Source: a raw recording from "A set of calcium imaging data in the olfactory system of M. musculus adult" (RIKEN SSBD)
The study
In vivo two-photon GCaMP imaging of the adult mouse olfactory system (sensory neuron cell bodies, their axon terminals in glomeruli, and mitral/tufted cells), comparing activity during nasal airflow and during odors at several dilutions.

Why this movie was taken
It is one trial of a concentration series that also includes a blank, other acetophenone dilutions and guaiacol. The mouse is alive and tracheotomized, with artificial sniffing, one cycle per 0.6 s (inferred). The odor is acetophenone 1:8100 (inferred from the file label). GCaMP3 reports calcium in mitral/tufted cells, inferred to be their dendrites in glomeruli. Both panels show the same 493 x 24 µm strip, 0.66 µm per pixel, enlarged 3x. Top: gray fluorescence, fixed contrast, lightly smoothed. Bottom: dF/F against the 48-53 s mean, 4 µm blur, detector offset not subtracted; black no change, red +30%, yellow +80%, white +150% or more, blue -25%, cyan -50%. 208 frames, 0.105 s apart, each the mean of 3 scans, cover 48.0-69.8 s of a 73 s recording. Stimulus times are not recorded; onset at about 55 s is inferred from other trials in the series, and offset is unknown. No motion or bleaching correction; no breathing trace.

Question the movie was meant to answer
Does calcium signal along the strip change during the trial at this odor dilution, and if so where, when and in which direction?

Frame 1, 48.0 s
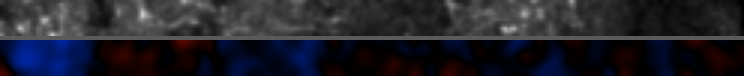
Mitral and tufted cells, the output neurons of the olfactory bulb, are at rest here before odor arrives, though their calcium is not perfectly steady. Each bright, mottled patch along the strip is probably a glomerulus or part of one, its grain made by GCaMP3-filled dendritic tufts, and the dim gaps are probably the borders between glomeruli or sparsely labelled tissue. In the mouse, sensory axons carrying one receptor type converge on a glomerulus and release glutamate onto these tufts. Depolarization then admits calcium, while periglomerular and other local interneurons restrain both the axon terminals and the tufts. Because many sensory neurons also respond to air pressure, artificial sniffing alone can drive this circuit rhythmically.

The trial asks which glomeruli dilute acetophenone excites or suppresses against that airflow-driven background. At this instant the patch at one end sits about 10-15% below its own 48-53 s mean, its neighbor is slightly above, and a third patch is mildly below, so the glomeruli are not all moving together. The low patch may be between bursts of sniff-driven or spontaneous activity; a small tissue shift could also contribute. One frame cannot separate these, and it shows no odor response.

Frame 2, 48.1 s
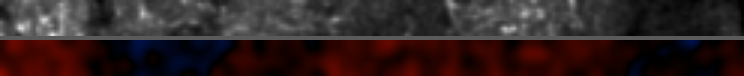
The mitral/tufted tufts in the end patch regain fluorescence within one frame, going from about 11% below their 48-53 s mean to about 10% above it, while the neighboring patch slips from slightly above to slightly below. Most of the rest of the strip, including the third patch that was mildly low, now sits a little high. This is still about 7 s before the inferred odor onset, so acetophenone is an unlikely cause.

A sniff-driven burst of glutamate from the sensory axons could lift tuft calcium this quickly, and the bright grains brighten in place, which argues against a sideways shift. The neighbor's fall is only about 4%, small enough for calcium being cleared between bursts, since GCaMP3 releases calcium with a half-time near 0.13 s at body temperature in vitro (PMC4630588). Slight axial movement or noise could also contribute. If airflow drives these swings, they should recur about every six frames; a single swing cannot show that, so this remains baseline fluctuation.

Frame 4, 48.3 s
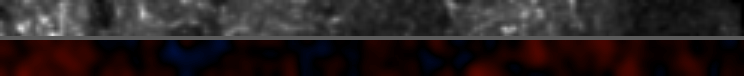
The mitral/tufted tufts in the end patch complete a brief swing. Their fluorescence climbs further to about a fifth above the baseline mean near 48.2 s, then loses most of that gain within a frame and is only slightly high now. Most of the strip beyond the neighboring patch rises and falls with it, while that neighbor stays mildly low and is now back near its mean.

A sniff-timed burst remains a reasonable explanation. The end patch falls from +18% to +6% in about 0.1 s, which is quick but possible for GCaMP3 if part of the resting fluorescence is itself calcium-dependent and drains between bursts. The grain keeps its position, so sideways movement is not producing the swing. A small axial movement of the bulb, from the animal's own breathing through the tracheotomy or its pulse, could also change brightness, though it would have to act oppositely on one glomerulus. Only half an artificial sniff cycle has passed, so rhythmicity remains untested, and this is still pre-odor baseline.

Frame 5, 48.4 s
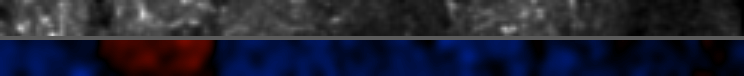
The mitral/tufted tufts of the neighboring glomerulus now brighten together, from their baseline mean to about 7% above it in one frame, and up to about 12% in places, while the end patch and nearly all the rest of the strip fall to a few percent below theirs. The rise fills the bright patch and stops at its borders, as expected if these tufts share one set of sensory axons and receive a common burst of glutamate. This glomerulus may therefore be driven at a different sniff phase from the others, as is known for mitral/tufted cells elsewhere. It may instead be released from inhibition as the others fall quiet.

A rise confined to one glomerulus, with its grains in place, fits shared calcium entry better than tissue movement. Axial movement or a change in overall brightness could still contribute to the nearly strip-wide fall, but that fall is small enough to be ordinary calcium clearance. The pattern resembles 48.0 s, but a full 0.6 s cycle has not yet passed, and odor is not expected yet.

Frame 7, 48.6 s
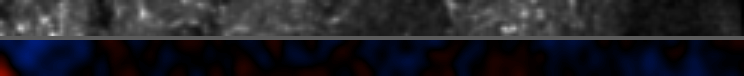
The mitral/tufted tufts appear to complete one cycle and start another, the first hint that these baseline swings are rhythmic. The end glomerulus drops to about 15% below its mean near 48.5 s while its neighbor stays raised by about 6%, which nearly repeats the arrangement at 48.0 s. By 48.6 s the end patch has partly recovered, its outer corner is already above the mean, and the neighbor and the rest of the strip are back near theirs.

A return after 0.5-0.6 s fits the artificial sniff period, with airflow probably driving the sensory axons of most glomeruli together and the second one out of step. The recovery within one frame is a rise, so a fresh burst of calcium entry can explain it. Rhythmic axial tissue movement is still a rival, since an anesthetized mouse's own breathing can run at a similar rate, although the grain shows no sideways shift. One repeat cannot separate the two, and odor is still not expected.

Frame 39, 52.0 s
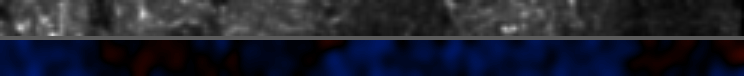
The mitral/tufted tufts are still cycling around the same baseline just over three seconds later, so the resting rhythm has persisted without a lasting rise or fall. The end glomerulus again sinks to about 16% below its mean, rebounds to about 14% above, and returns to mildly low after about 0.6 s. Its neighbor runs nearly opposite, about 5% high during that trough and slightly low during the rebound.

The recurrence strengthens the rhythm that one repeat only hinted at: successive peaks come every 0.5-0.6 s, matching the artificial sniff. Most of the strip, including the third patch, rises with the end patch, whereas the second glomerulus lags by nearly half a cycle. Airflow-driven sensory input shared by most glomeruli, with a delayed input or phase-shifted inhibition in the second, would explain this. The grain does not move with the rhythm, and falls of about 30 percentage points over 0.3 s are within reach of GCaMP3, so calcium is the simpler reading, with axial movement not excluded. This is the pre-odor reference; it shows no acetophenone response.

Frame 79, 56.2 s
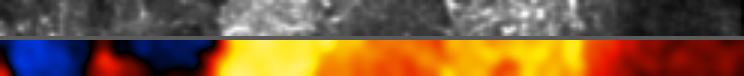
Mitral/tufted tufts in much of the strip now carry a large calcium response, most likely to acetophenone: the blank trial of this same strip shows no such rise in these glomeruli. It began abruptly at about 55.1 s in the third glomerulus and the dim stretch beside it, and strengthened in the fourth, bright patch about 0.1 s later. The third reaches nearly +150% by 55.5-55.9 s and the fourth about +125% at 55.9 s. Both then ease but stay far above baseline, so sniff-timed glutamate release probably rides on calcium that GCaMP3 has not cleared between sniffs. Tissue just beyond the fourth joins more slowly.

The second patch stays near or just below baseline up to its border with the third, and its sniff swing has flattened. It may lack acetophenone-sensitive receptors, or local interneurons may restrain it. The narrow dim zone between it and the end glomerulus rises by about 30%. The end glomerulus is changing state: it holds 10-20% above baseline from 55.2 to 55.8 s, skipping its expected trough, then falls to about 16% below by 56.2 s. That suggests brief excitation giving way to inhibition or failing input. Movement cannot readily explain such patch-specific gains. The wide dim stretch reaches about +100%, so it is probably weakly labelled glomerular tissue rather than a border, though scattered light may contribute.

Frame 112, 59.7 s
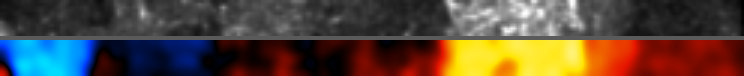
The glomeruli have diverged: one sustains its excitation, one loses it, and one is now clearly suppressed. Mitral/tufted tufts in the fourth, bright patch still cycle between roughly +65% and +115%, so each sniff probably brings fresh glutamate rather than leaving slowly decaying calcium. Tissue just beyond it pulses too, peaking slightly later. The third patch fell from over +100% to about +20% within two seconds and now stays near baseline, with a sniff-timed rise to only about +23%. Because the fourth is still being driven, odor is probably still present, so receptor adaptation, synaptic depression or growing local inhibition are the likelier causes. The dim stretch fell too, despite bordering the still-active fourth patch, so little of its signal is light scattered from there.

Most of the end glomerulus sank to nearly 40% below baseline by 56.8 s, now stays just over 40% below, and has almost wholly lost its swing. Because the rhythm itself vanished while other glomeruli keep cycling, its baseline rhythm was probably calcium driven by airflow rather than movement. Interneurons driven by active glomeruli may suppress its input or tufts. Alternatively, its sensory neurons may be so strongly driven that their firing fails. In the blank trial this glomerulus is instead excited from about 55.8 s, so its suppression belongs to the odor and not to the airflow alone.

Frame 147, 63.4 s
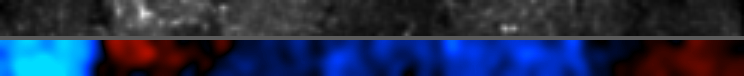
The bulb has moved from excitation into a suppressed after-state. The fourth glomerulus kept pulsing to about +115% until near 60.8 s, gave a last pulse of about +100% at 61.2 s, then decayed past baseline by 62.0 s with no further burst. Its mitral/tufted tufts now stay about 20% below baseline through a whole cycle, with little sniff rhythm, and the neighboring dim stretch sits about 12% below. Odor probably ended near 61.5 s: the fourth stops at nearly this moment at other acetophenone dilutions, and signals switch close to it in the blank and guaiacol trials too.

Airflow evidently continues. The third patch, after dipping to nearly 20% below baseline with no clear pulses, swings again to about +13% near 63.0 s, and the tissue beyond the fourth peaks slightly later. The second glomerulus has regained its rhythm and now rises to about +8%. Sensory neurons that were strongly driven may be adapted, or their terminals or tufts inhibited, blunting airflow input to the fourth glomerulus. Bleaching would not spare other patches, and the blank shows no comparable loss.

The end glomerulus remains flat at about −45%. Because no strongly excited glomerulus remains in view, its suppression needs slow inhibition, active glomeruli outside the strip, or a lasting failure of sensory drive, which weakens the case for inhibition from active neighbors.

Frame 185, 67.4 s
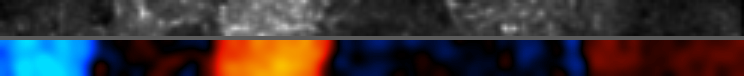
The third glomerulus has become excited again and is strongly coupled to the sniff rhythm, about 6 s after the odor probably ended. Its pulses began growing near 63 s, reached about +54% by 64.8 s and have held near +60% since 66 s. Its mitral/tufted tufts now swing between roughly +18% and +60% each cycle, so even their trough exceeds the +13% peak near 63.0 s. The gain fills the patch to its borders with its grain in place, so it is probably shared calcium entry, and its earlier decline was reversible. This may be rebound, with airflow-driven input released from inhibition or adaptation and exceeding its pre-odor strength. Lingering dilute odor is a rival explanation.

The fourth glomerulus and dim stretch are recovering too: they now cycle from about 15% below baseline to within about 3% of it, so their blunted airflow response is returning. The second patch peaks at about +15% as the third troughs, keeping its different phase with a larger swing than before odor.

The end glomerulus remains flat near −45%. Its suppression therefore outlasts the others', suggesting glomerulus-specific inhibition or reduced sensory input.

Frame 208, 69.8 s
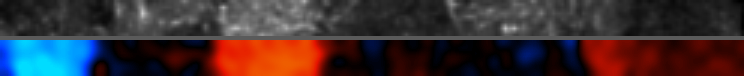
The third glomerulus is starting to settle, though its mitral/tufted tufts still follow every sniff. They fall from about +50% to +11% near 69.4 s and regain about +48% within two frames, against roughly +18% to +60% earlier. Both peak and trough are lower while the swing stays wide, so the sustained calcium is probably waning while airflow-driven glutamate keeps arriving. That fits a fading rebound, or lingering odor washing out.

The fourth glomerulus and dim stretch are still recovering. Their troughs have lifted to about 11% below baseline and their peaks now reach it, so airflow-driven calcium is returning slowly. The tissue beyond peaks about a frame after the third, at up to +20% near the fourth's edge, and the second patch rises to about +10% as the third troughs, so phase differences persist.

The end glomerulus stays flat near −45%. Its tufts may have lost nearly all airflow-driven calcium, leaving GCaMP3's resting glow, although this fluorescence also includes an unsubtracted detector offset. The trial therefore shows glomerulus-specific excitation and suppression that outlast a single sniff, and the changes after about 61.5 s are probably after-effects of the odor.

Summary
Sensory axons release glutamate onto mitral/tufted tufts within glomeruli, while local interneurons restrain both partners; GCaMP3 reports the tufts' calcium. From 48 to 55 s, tufts cycled every 0.60 s, matching artificial sniffing. Most glomeruli moved together and the second ran nearly opposite. At about 55.1 s the third glomerulus and the dim stretch were excited, and the fourth within 0.1 s (peaks near +150%, +105% and +125%). The end glomerulus was briefly excited, then fell from 55.9 s to about 40% below baseline by 57 s and lost its rhythm. By 59.7 s the third had nearly returned to baseline while the fourth still pulsed.

The fourth's last pulse came at 61.2 s. It crossed baseline at 62.0 s, sank to −20% and was recovering by 69.8 s. That stop probably marks odor ending near 61.5 s, so the third's earlier decline reflects adaptation or inhibition. The third rebounded from about 63 s to pulses near +60%, easing by 69.8 s; the end stayed near −45%.

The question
Yes, calcium changes along the strip in both directions. Against 48-55 s, 56.2 s shows excitation of the third and fourth glomeruli and the dim stretch between them; 59.7 s shows sustained, lost and suppressed responses side by side; 63.4 s shows suppression after excitation; 69.8 s shows late excitation with persistent end-glomerulus suppression. The second glomerulus shows little lasting change. In the blank trial of the same strip, none of these excitations, suppressions or rebounds appears in the third, fourth or end glomerulus; only the end glomerulus brightens, to about +50%. The 1:900 and 1:2700 trials repeat the pattern closely, and guaiacol gives a different one, exciting the dim stretch while the third stays flat. The changes are therefore attributable to acetophenone with good confidence, although stimulus times are inferred and each dilution was checked in one trial. These three dilutions differ little in early size, so the responses look near saturation.

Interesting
1. The end glomerulus is excited briefly, then loses its sniff swing and stays about 45% low. It does this at all three dilutions, but in the blank it is excited, perhaps by trace odor. It may be very sensitive to acetophenone, with sensory neurons driven until firing fails, or it may be inhibited by other glomeruli; a bulb model predicts that the highest-affinity inputs give output that only declines as concentration rises, through lateral inhibition (PMC11908152). I am fairly sure it is physiological, since the blank shows no such fall. Test much lower dilutions, image sensory terminals with tufts, and block GABA receptors.

2. The third glomerulus becomes excited from about 1.5 s after the likely offset. The same happens at 1:2700, later at 1:900 (after about 66 s), and not in the blank, so it depends on the preceding odor. Rebound from inhibition or adaptation could cause this, as could lingering odor falling back into an effective range. Record odor concentration at the nose, vary pulse length, and stop airflow after odor.

3. The second glomerulus cycles nearly half a sniff behind the others, in the blank and other trials too. A different sensory delay or local inhibition could produce this. The rhythm is probably calcium: the tissue does not shift sideways with it, and it vanished from the end glomerulus while others kept cycling. Axial movement is unlikely but unmeasured. Record airflow and breathing, change the sniff rate, and add a calcium-insensitive reference fluorophore.

